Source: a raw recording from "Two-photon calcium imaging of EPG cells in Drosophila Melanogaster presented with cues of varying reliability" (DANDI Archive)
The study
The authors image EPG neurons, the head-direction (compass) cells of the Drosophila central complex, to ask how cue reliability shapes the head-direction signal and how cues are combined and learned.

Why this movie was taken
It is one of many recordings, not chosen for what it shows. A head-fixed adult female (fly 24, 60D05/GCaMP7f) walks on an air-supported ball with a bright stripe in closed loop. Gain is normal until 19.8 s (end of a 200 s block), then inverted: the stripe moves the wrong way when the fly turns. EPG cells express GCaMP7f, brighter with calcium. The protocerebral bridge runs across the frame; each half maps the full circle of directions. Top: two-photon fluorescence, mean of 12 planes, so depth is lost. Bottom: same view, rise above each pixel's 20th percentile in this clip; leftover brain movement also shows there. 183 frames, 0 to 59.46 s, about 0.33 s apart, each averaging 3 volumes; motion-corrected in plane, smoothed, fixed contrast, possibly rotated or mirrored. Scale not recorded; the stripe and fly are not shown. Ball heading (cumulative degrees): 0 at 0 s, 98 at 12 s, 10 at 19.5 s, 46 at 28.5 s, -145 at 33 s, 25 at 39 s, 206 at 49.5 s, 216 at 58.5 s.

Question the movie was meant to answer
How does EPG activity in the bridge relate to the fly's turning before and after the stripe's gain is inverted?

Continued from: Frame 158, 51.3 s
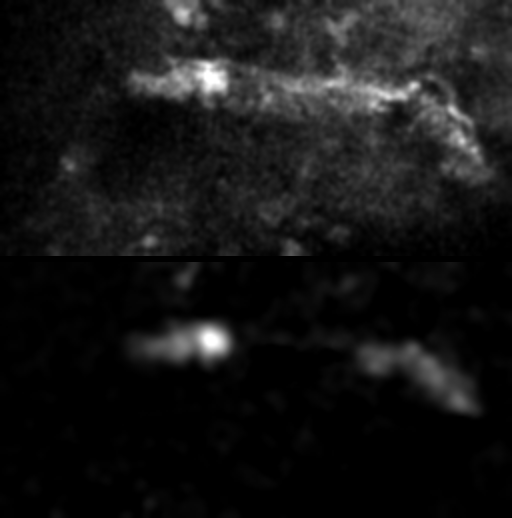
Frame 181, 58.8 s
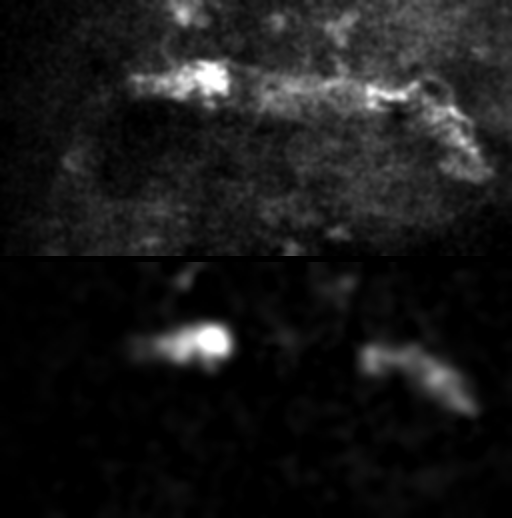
The compass holds its direction for about seven seconds, while its strength rises and falls, and then strengthens without a clear rotation. EPG terminals in the same glomeruli of both arms stay active throughout, so recurrent excitation probably maintains the bump on weak drive. It brightens for about a second around 55 s, most clearly in the opposite arm, and is weakest near 58 s. By 58.8 s the peak glomerulus and its lateral neighbour brighten sharply, the opposite arm gains calcium too, and the midline is silent. Both copies grow together, which suggests renewed common drive, perhaps from walking, with inhibition keeping other cells quiet.

Some of this is probably movement: at about 55 and 58.5 s the tissue outside the bridge also brightens and a faint signal appears along the midline, as a small axial shift would give. The doubling of the lateral neighbour by 58.8 s is larger than that.

Ball heading is 207 degrees until 54 s and 216 or 217 from 55.5 s, so a stationary bump fits a fly that made little net turn, and with little turning the two cues barely conflict. The bump sits near its 33 s position, when heading was almost exactly one full turn lower, although the copy in the opposite arm lies one or so glomeruli nearer the midline. Since either gain would return the stripe there too, this match cannot show which cue placed it.

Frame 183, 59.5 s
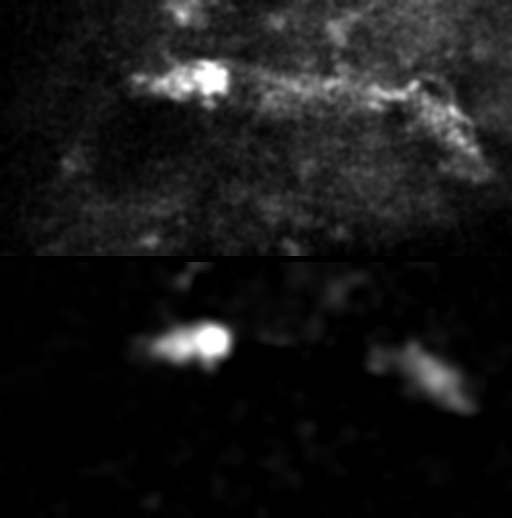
The compass holds its direction to the end of the clip and stays strongly active, so the strengthening at 58.8 s was not a one-frame flash. It outlasts the brief brightening of surrounding tissue, so it is mostly calcium rather than brain movement. In the arm with the strongest signal, EPG terminals in the peak glomerulus remain bright, while the lateral neighbour brightens further at 59.1 s and partly falls back by 59.5 s. In the opposite arm, the innermost active glomerulus fades over both steps, leaving calcium concentrated farther out, where the outer end briefly dims and recovers; the tip itself stays silent. The two copies do not make a matched shift overall, so this is probably that copy sharpening through inhibition, with at most a slight slip toward the wrap-around point in the last frame.

No heading is given after 58.5 s, so this adds nothing about cue control. Across the clip, the bump's net rotation fitted the inverted stripe in two large turns and self-motion in a third, so these few episodes show no fixed winner and cannot establish learning.

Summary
EPG neurons hold a heading estimate as one bump on the ellipsoid body ring, copied into each half of the bridge. In other work, recurrent excitation and broad inhibition confine this bump, PEN neurons rotate it during turns (PMC5440168), and inhibitory visual ring neurons anchor it through plastic synapses (PMC12724720).

At normal gain, the bump began near the wrap-around point, with calcium at the midline and both tips. It rotated one way from 6.5 s to about 11 s, growing weak and broad, returned from 12 to 14.4 s, and shifted the other way at 18.3 to 19.3 s. After the gain inverted at 19.8 s, it wobbled until about 30 s. It then rotated far into one arm (29.7 to 33.0 s), held, and returned from 36.3 to 39.5 s. It held again, then left in the same direction as before, with a stall, from 45.7 to 49.3 s. It dimmed, kept its direction for about seven seconds with fluctuating strength, and strengthened from 58.8 s to the end. The two copies usually shifted together, which supports bump rotation over brain movement.

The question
Partly. At normal gain the bump followed heading in direction and rough size (up with 98 degrees by 12 s, back with the fall to 10 by 19.5 s), but late at first and early on the return. After inversion the relation reversed for two large turns. As heading fell 191 degrees (28.5 to 33 s), the bump held, then rotated about 150 degrees the "rising" way; as heading rose 170 degrees (33 to 39 s), it held, then went back. This is stripe-following. In the third turn it had its original sign: it hardly moved while heading rose from 9 to 61 degrees (40.5 to 45 s), then advanced, stalled and advanced as heading rose by 75, 19 and 51 degrees in successive 1.5 s steps, which fits self-motion. The bump stayed put when net heading barely changed (49.5 to 58.5 s). The limits are few turns, heading every 1.5 s, no stripe record and turns near 180 degrees, so neither fixed cue control nor learning is established.

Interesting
1. The cue that moves the bump seemed to change, from the stripe (about 30 to 39 s) to self-motion (45.7 to 49.3 s). In another fly of this dataset (fly 17), the bump followed the inverted stripe through most of the next 25 s, so stripe-following is not peculiar to this one. Moderate confidence for the first two turns, lower for the third, where the bump was broad and the stripe would lead to nearly the same end position. Test with finer heading and stripe traces over the whole inverted block.

2. At 46.7 to 47.7 s the bump became broad, then sharpened at 48.0 s. Conflicting PEN and visual input may flatten it until one wins. Low confidence: it was equally broad near 10 s at normal gain, so conflict is not required. Compare bump width with cue mismatch at matched turning speed, and silence ring neurons.

3. Bump strength changed without lasting rotation: dim near 58 s, strong from 58.8 s. Drive may vary separately from encoded direction, perhaps with walking. The final rise outlasts a brief brightening of surrounding tissue and is fairly certain; the dimming after 49.3 s and the rise near 55 s coincide with tissue brightness changes and may be partly axial movement. Regress amplitude on walking speed, using a calcium-insensitive fluorophore to control for movement.

